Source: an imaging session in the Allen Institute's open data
# Parvalbumin cells in one mouse's visual cortex largely agree near the surface and diverge deeper down

Parvalbumin (PV) interneurons are often described as the cortex's averagers: each sums the activity around it and returns a blanket of inhibition. In the primary visual cortex of one mouse watching films, that description fitted the PV cells of the top 200 µm, which rose and fell largely together. It fitted poorly from 300 µm down. There the cells were about as dependable, but a fifth to a third of all pairs, depending on the film, tended to move in opposite directions. Judged by the screen's flicker, some deep cells favoured rapidly changing scenes and others steady ones, and the two kinds lay side by side. Yet their average had almost exactly the time course of the cells above.

The mouse was unusual too. It ran about two kilometres during the session and, with nothing to gain, tended to speed up and brake at the same moments of a film each time it came round.

## The cells and the experiment

From other work, most cortical PV cells are fast-spiking basket cells. They inhibit the cell bodies of nearby excitatory neurons and of each other, and so control how strongly and when the circuit fires. In layer 4 they receive strong input directly from the thalamus. In layers 2 and 3 they are driven mainly by other cortical neurons.

The mouse was a 15-week-old male whose PV cells made the calcium indicator GCaMP6s. A two-photon microscope followed eight planes of one 400 µm wide column, each about 9.5 times a second. The plane at 50 µm held only fine processes. The others held 75 distinct cell bodies: 22 "upper" cells at 104 to 204 µm, in layer 2/3; nine at 246 µm; and 44 "deep" cells at 304 to 400 µm, probably in lowest layer 3 and layer 4. Layers are inferred from depth alone.

This was a passive session at the starting stage of a learning study, with no task or reward. The head-fixed mouse, free to run on a disc, watched 76 minutes of film. In the middle, one 81-second film played 20 times in a row. Before and after came 49 minutes of footage shown once.

The pictures themselves were not available. A little screen light reached the detector, however, and left a rough record of the screen's brightness and its scene cuts. This stray light accounts for well under 1% of a typical cell's variation once the local background is removed. The focus also crept during the session, so "activity" here means a cell's fluorescence relative to its own average over the surrounding few minutes. It reflects firing smoothed over a second or so.

## Every cell followed the film

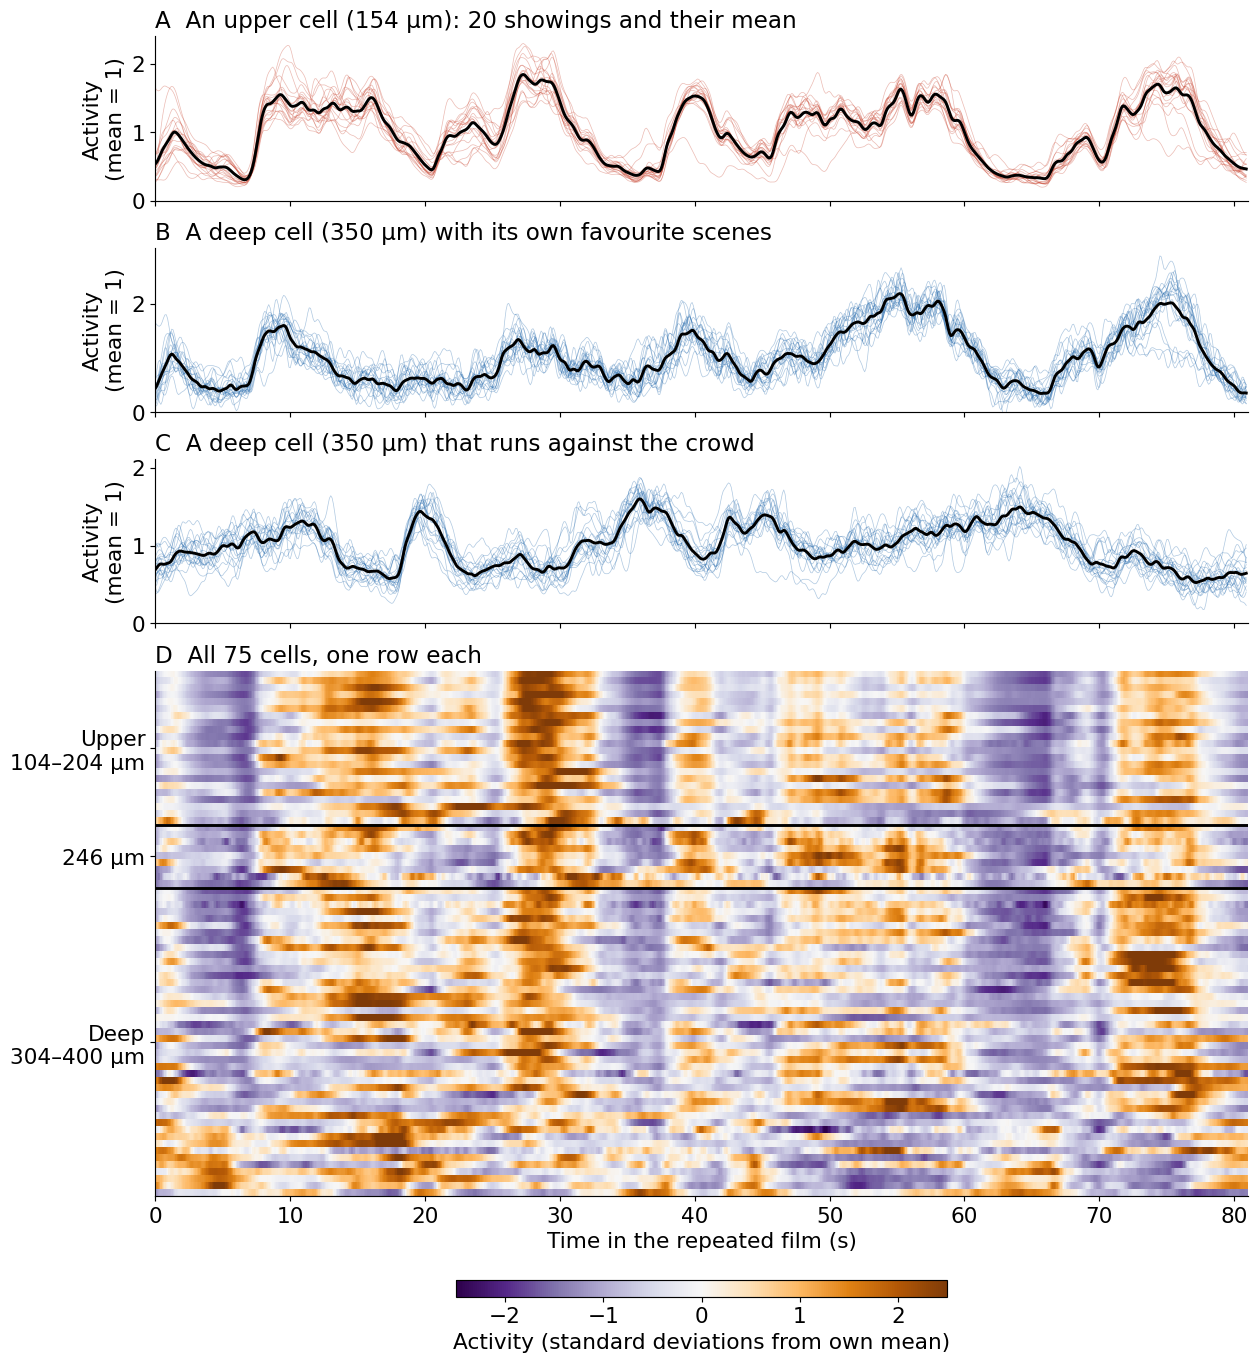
No cell was indifferent to the film. In all 75, the response repeated better than it did when the showings were shifted in time at random. A single showing correlated with the average of the other 19 at a median of 0.85, and the film predicted 71% of a typical cell's variation on a showing. Panels A to C show how closely the individual showings overlie one another.

The cells responded with broad swells lasting seconds. A typical cell spent a third of the film in the top half of its range, and its signal was about three times higher in its best scenes than in its worst. Together the cells identified which of the film's 81 seconds was on screen in 90% of held-out cases, against 1% by chance. Their average alone managed 7%. Most of what PV cells carried about the scene therefore lay in the differences between them.

Such dependability is what one expects of neurons that pool many inputs and fire fast, so that the accidents of single inputs cancel. The mouse's nearly constant running probably helped by holding the cortex in one state. Cells too quiet to be seen would have been missed, so unresponsive PV cells may still exist.

## Upper cells agreed and deep cells did not

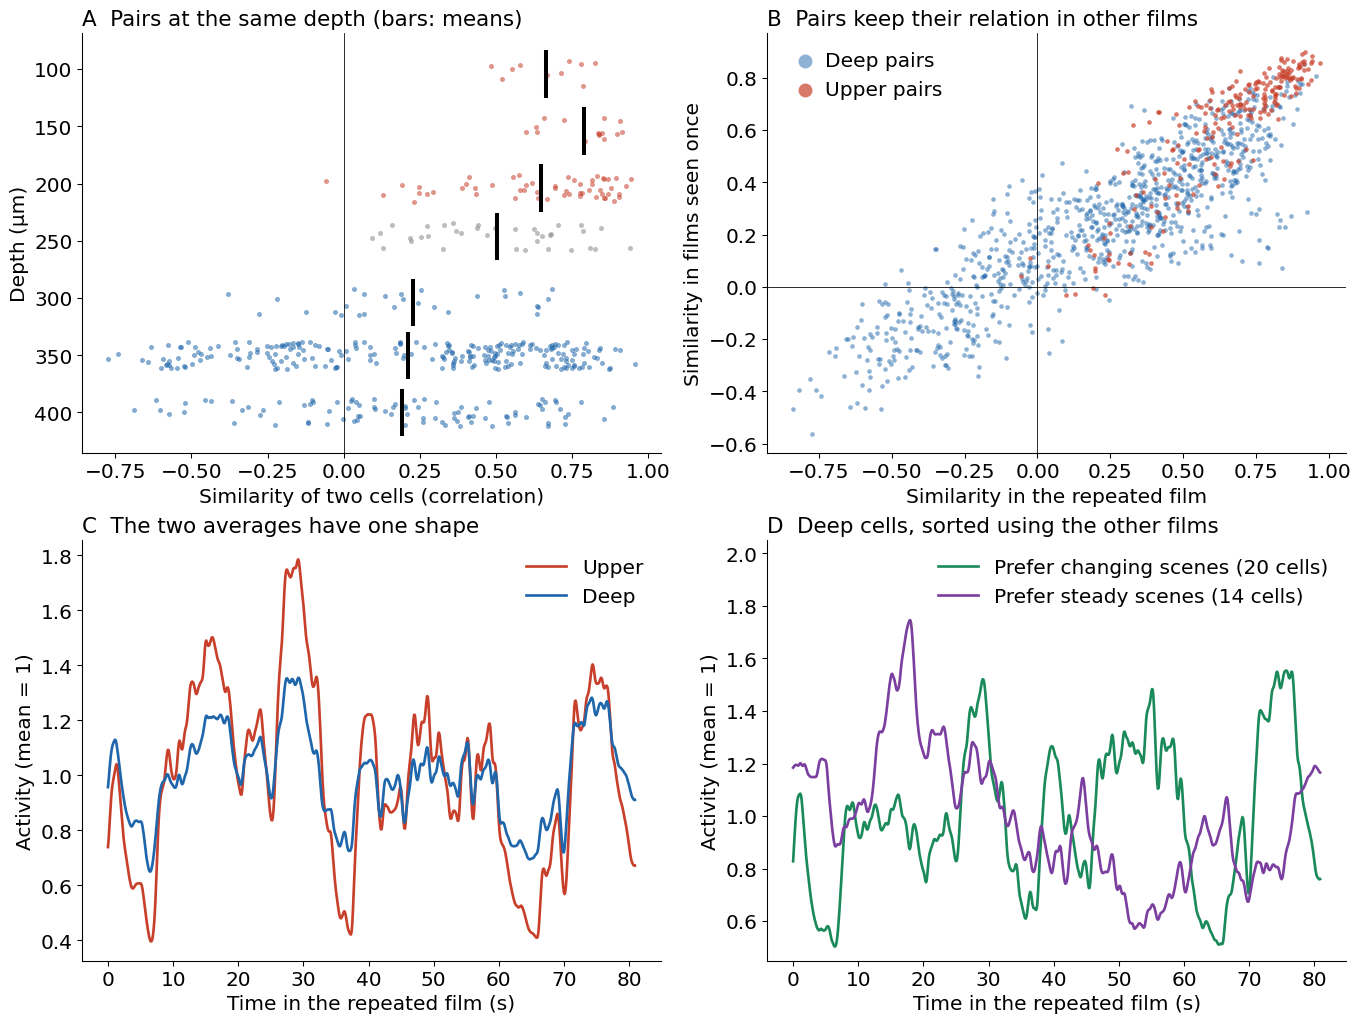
The film responses of two upper cells correlated on average at 0.64, after allowing for noise. For two deep cells the figure was 0.22. Only 2 of 231 upper pairs were negatively correlated, against 293 of 946 deep pairs, or 31%. The change came over about 100 µm (panel A). Similarity was 0.65 to 0.79 in the three upper planes, 0.50 at 246 µm, and 0.19 to 0.23 in the three deep planes. One shared time course accounted for 68% of the upper cells' film response and 40% of the deep cells'.

These relations belonged to the cells and carried over to other films. In the footage shown once, upper pairs correlated at 0.61 and deep pairs at 0.23, both before and after the repeated film. Largely the same pairs agreed and disagreed (panel B), though only 20% of deep pairs were now negative.

Deep cells were dimmer, but poor signal does not explain their disagreement. Their median repeatability was 0.85, against 0.89 above. Among only the most repeatable cells the contrast was 0.67 against 0.29, and among cells of comparable brightness it was 0.51 against 0.20. It also remained when the glow of the surrounding tissue was left in. The deep planes were scanned by a different beam from the upper ones, but so was the plane at 246 µm, whose cells were closer to the upper cells in their agreement.

The deep cells' average nonetheless matched the upper cells' average, with a correlation of 0.95 and a smaller swing (panel C). A recording that pooled PV cells would have reported much the same signal at both depths.

One possible mechanism is successive averaging. Deep PV cells may each inherit the preferences of a limited set of thalamic or local inputs, while upper PV cells sample a population in which those streams have already mixed. The upper cells' similarity fell with separation, from about 0.7 within 200 µm to 0.52 beyond 300 µm. That suits local averaging, though distant cells also view different parts of the screen. Deep cells showed no such trend. No connections were measured, so this account is a hypothesis.

The upper cells were not copies of one another, either. Twenty-two of them identified the film's second as well as 22 deep cells did, 79% against 77%. Their differences were small but dependable. That agrees with Znamenskiy and colleagues (Neuron, 2024), who found that layer 2/3 PV cells are broadly tuned yet varied, and most strongly inhibit the pyramidal cells that respond as they do.

## Deep cells divided over how fast the scene changed

About a third of the deep cells' disagreement in the repeated film lay along one dimension. Within some shots the screen's brightness flickered quickly, as it would when the camera or large objects move. Within others it held steady. In the footage shown once, 20 of the 44 deep cells were significantly more active during changing scenes, and 14 during steady ones, though the split depends on how flicker is gauged. The preferences were modest, with correlations from −0.35 to +0.44. They were very stable, agreeing across cells at 0.95 between the early and late footage, and neither running speed nor overall brightness accounted for them.

These preferences predicted how the cells would behave in the repeated film (panel D). Cells of the same kind correlated at 0.53 to 0.54, approaching the upper cells' agreement. Cells of opposite kinds correlated at −0.12. The steady-scene cells peaked about 18 seconds into the film and were quietest near 55 seconds, when the others were close to their highest. The deep population had no evident map: neighbours only 20 to 45 µm apart could correlate at −0.3 to −0.5.

The same dimension existed in the upper cells, where 11 favoured changing scenes and three favoured steady ones, but there it rode on a much larger common response. The two kinds may well be the ends of a continuum.

Three deep cells went further and opposed the upper population, both in the repeated film (correlations of −0.2 to −0.55) and, more weakly, in the other footage. The clearest is panel C of the first figure, which peaks when most cells are at their lowest.

A reasonable guess is that deep PV cells draw on inputs tuned to different speeds of image motion, and that inhibition between PV cells sharpens the contrast. If so, fast and slow scenes would each recruit their own inhibition near the input layer. Flicker is only an indirect sign of motion, however, and fine detail or contrast could be the feature that matters.

## The film steered the mouse

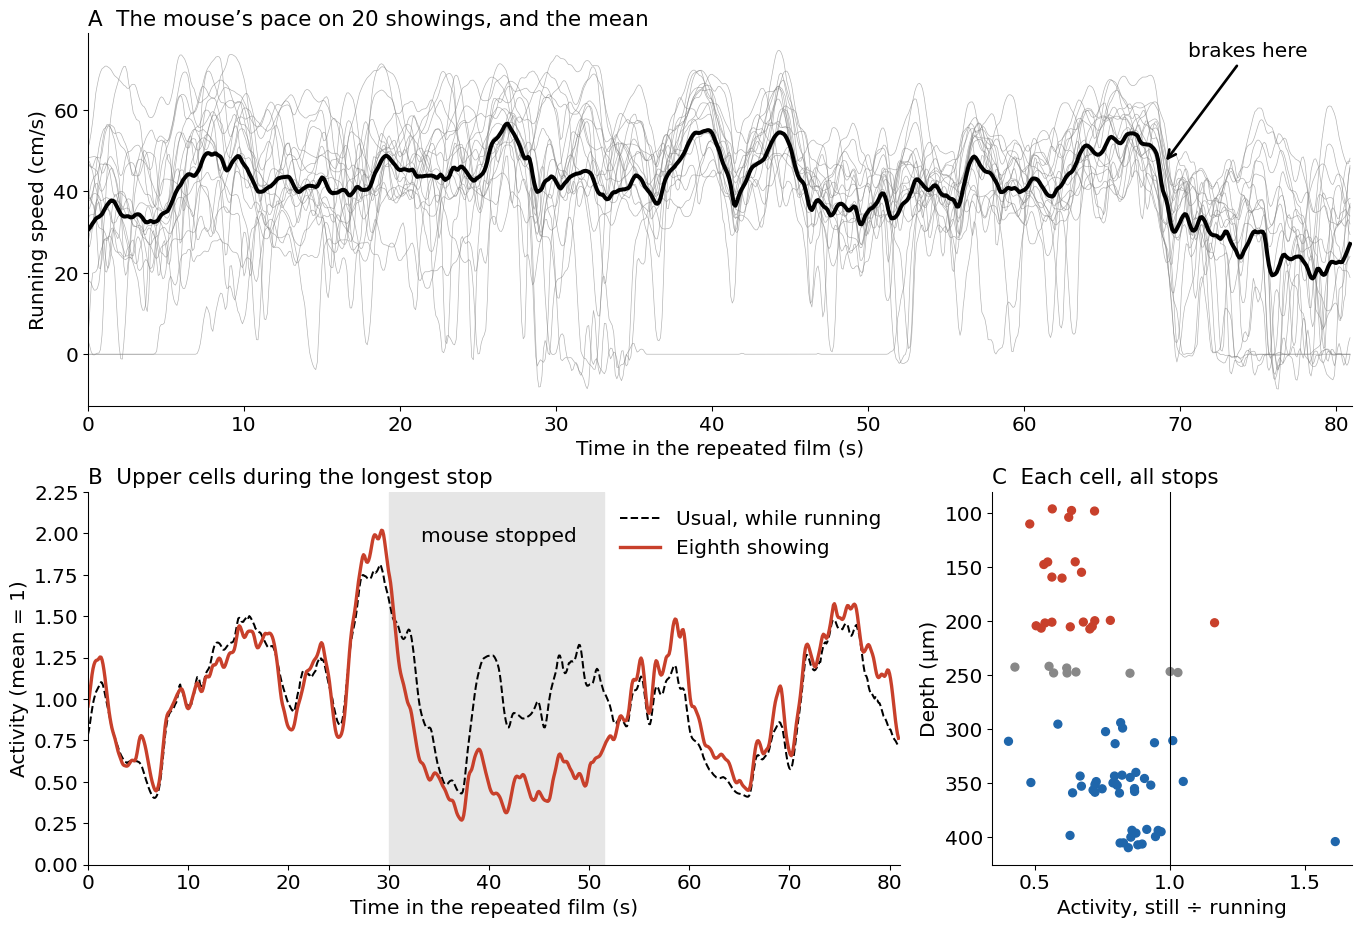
The mouse ran for 98% of the session at a median of 45 cm/s, easing from 54 cm/s in the first ten minutes to 38 in the last ten. Its pace was tied to the film (panel A). Speed on one showing correlated with the average of the others at 0.49, whereas randomly shifted showings never exceeded 0.22.

About 69 seconds into the film the mouse braked on every showing but the first, on average from 52 to 32 cm/s in under three seconds. Six of its eight longer stops during the repeats began in the film's last nine seconds. The other two both began at about 30 seconds. The films may have given an impression of self-motion or of an approaching obstacle, to which the mouse adjusted its stride. Without the pictures, that is a guess.

This raises the worry that the cells' apparent visual responses were really responses to running. They were not. Running predicted only 5% of a typical cell's variation, and repeatability was still 0.84 with that part removed. Eye movements and pupil size were not available, and if they also followed the film they could have contributed.

## Stopping mattered more than speed

While the mouse kept running, its pace had a modest effect. At a given moment of the film, upper cells were about 3% more active for each extra 10 cm/s. The deep cells' average changed by about 1% or less.

Stopping did much more (panels B and C). Compared with the same scenes seen while running, activity fell significantly in 64 of the 75 cells and rose in two. Upper cells lost a median of 37% and deep cells 18%. The upper cells fell further in each of the eight stops. The loss built up gradually: upper cells were down 21% in the first two seconds and 53% beyond eight seconds, which only three stops reached. The film's pattern remained visible at the lower level. Cells drifting into focus and cells drifting out of it both dimmed, which argues against a simple shift of the brain when the mouse halted.

A slow loss, about three times what the trend with speed predicts, suggests a change of arousal, perhaps the waning of acetylcholine or noradrenaline and of the excitation they support. The indicator's own slow decay contributes to the first seconds.

Running is known to raise PV activity during visual stimulation (Pakan and colleagues, eLife, 2016), but the depth gradient here was unexpected. That study found no significant difference between layers, with a trend towards a larger effect in layer 4. With a grey screen, Dipoppa and colleagues (Neuron, 2018) found that running more often suppressed than excited PV cells above 300 µm. Rich visual input may reverse that relation. The present result rests on only 72 seconds of stillness, in an animal for which stopping was exceptional.

One cell at 400 µm broke the pattern most clearly. It was 61% more active during stops, gave sparse bursts, and was the least repeatable of all, at 0.38. It may be a different type of neuron that carries the same genetic label.

## The brightest scenes and the end of the film lowered activity

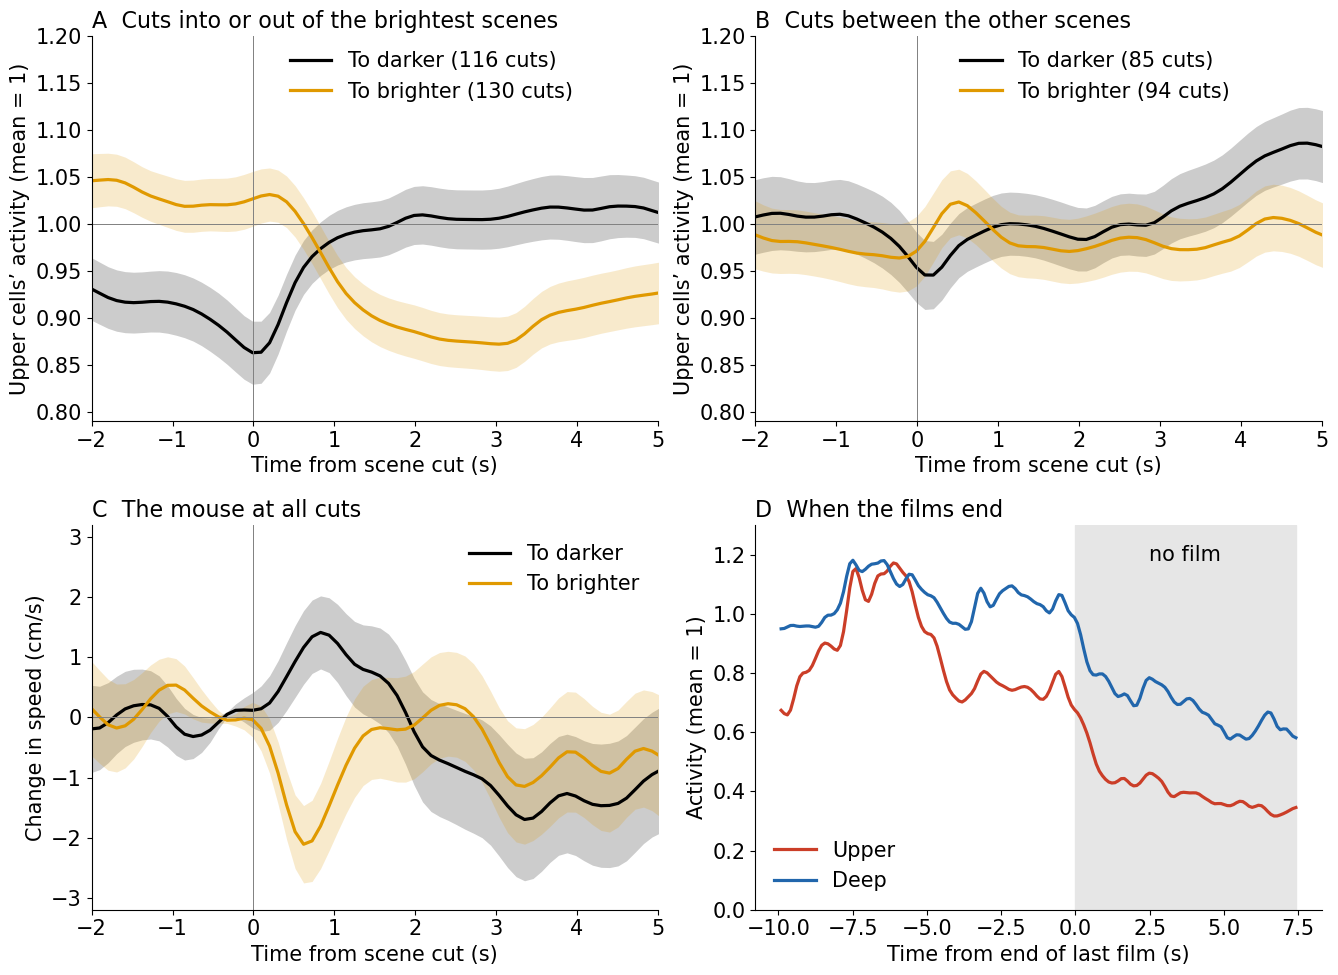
A scene cut did not in itself produce a large burst. What mattered was whether it entered or left the brightest fifth of the footage (panel A; shading shows standard errors). Within two seconds of 130 cuts into such scenes, upper cells fell by 9% of their mean activity and deep cells by 5%. After 116 cuts out of them, they rose by 10% and 6%. Forty-eight cells significantly favoured leaving these scenes and none favoured entering them. The rise began about 0.2 seconds after the cut and was a recovery: it took the upper cells from 12% below their mean back to about their mean.

Darkening as such did little. At 179 cuts between the other scenes, both populations changed by about 2% or less over the same interval, whichever way the brightness went (panel B). Upper cells were most active at middling brightness, and sat 20% below their mean in the brightest tenth of the footage and 11% below in the darkest. Scenes at either extreme may have been low in contrast and so have driven the cortex poorly. Overall, brightness explained only about 7% of the upper cells' variation.

The mouse reacted to cuts as well, gaining 1 to 2 cm/s after darkening and losing about as much after brightening (panel C). This was brief, not significant in the late footage alone, and too small to explain the cells' response.

When the last film ended, neither population gave a burst (panel D). Within three to seven seconds, 71 of 75 cells had fallen. The upper cells, already down to about 70% of their mean, reached a median of 34%, and the deep cells went from about their mean to 59%. The three deep cells that opposed the crowd stayed at or slightly above their means, so they did not need the film to keep them active.

The ending happened only once, and the mouse was slowing and may have stopped. But upper cells were also low, at 45%, just before the first film began, when it was running fast. Their high activity seems to have needed both something to see and an active animal.

## Twenty showings left the pattern of responses almost unchanged

Over 27 minutes of repetition, the depth of each cell's response, relative to its mean, did not fade. The last five showings gave a median of 1.00 times the first five, with the middle half of cells between 0.94 and 1.07. Mean activity on the first showing was only 1% above that on the second.

The pattern did shift slightly. Consecutive showings correlated at 0.79 and the most widely separated at 0.75, with some decline in 67 cells. The mouse's changing pace or arousal could account for that much. Even so, 67 of the 75 cells resembled their own early response, at the end, more than they resembled any other cell's.

One kind of change would have escaped notice. Between the start and the end of the session, 26 cells more than doubled in brightness and 20 fell below half, almost certainly because the focus moved. A slow, uniform scaling of firing cannot be separated from that. What held steady was each cell's pattern of preferred scenes and the relative size of its swings.

Hayden and colleagues (Journal of Neuroscience, 2021) found that the average activity of layer 4 PV cells during a grating falls as it becomes familiar over days. This session is a weak test of that: the moving focus could hide a fall in overall level, and whether the mouse had seen the film on earlier days is unknown. A larger change may also need more time, sleep, or a simpler stimulus than a film that keeps changing which inputs are active.

All of this comes from one column in one mouse. The depth difference held across three planes on each side and across separate sets of films. Whether it is a general feature of PV inhibition needs other animals.

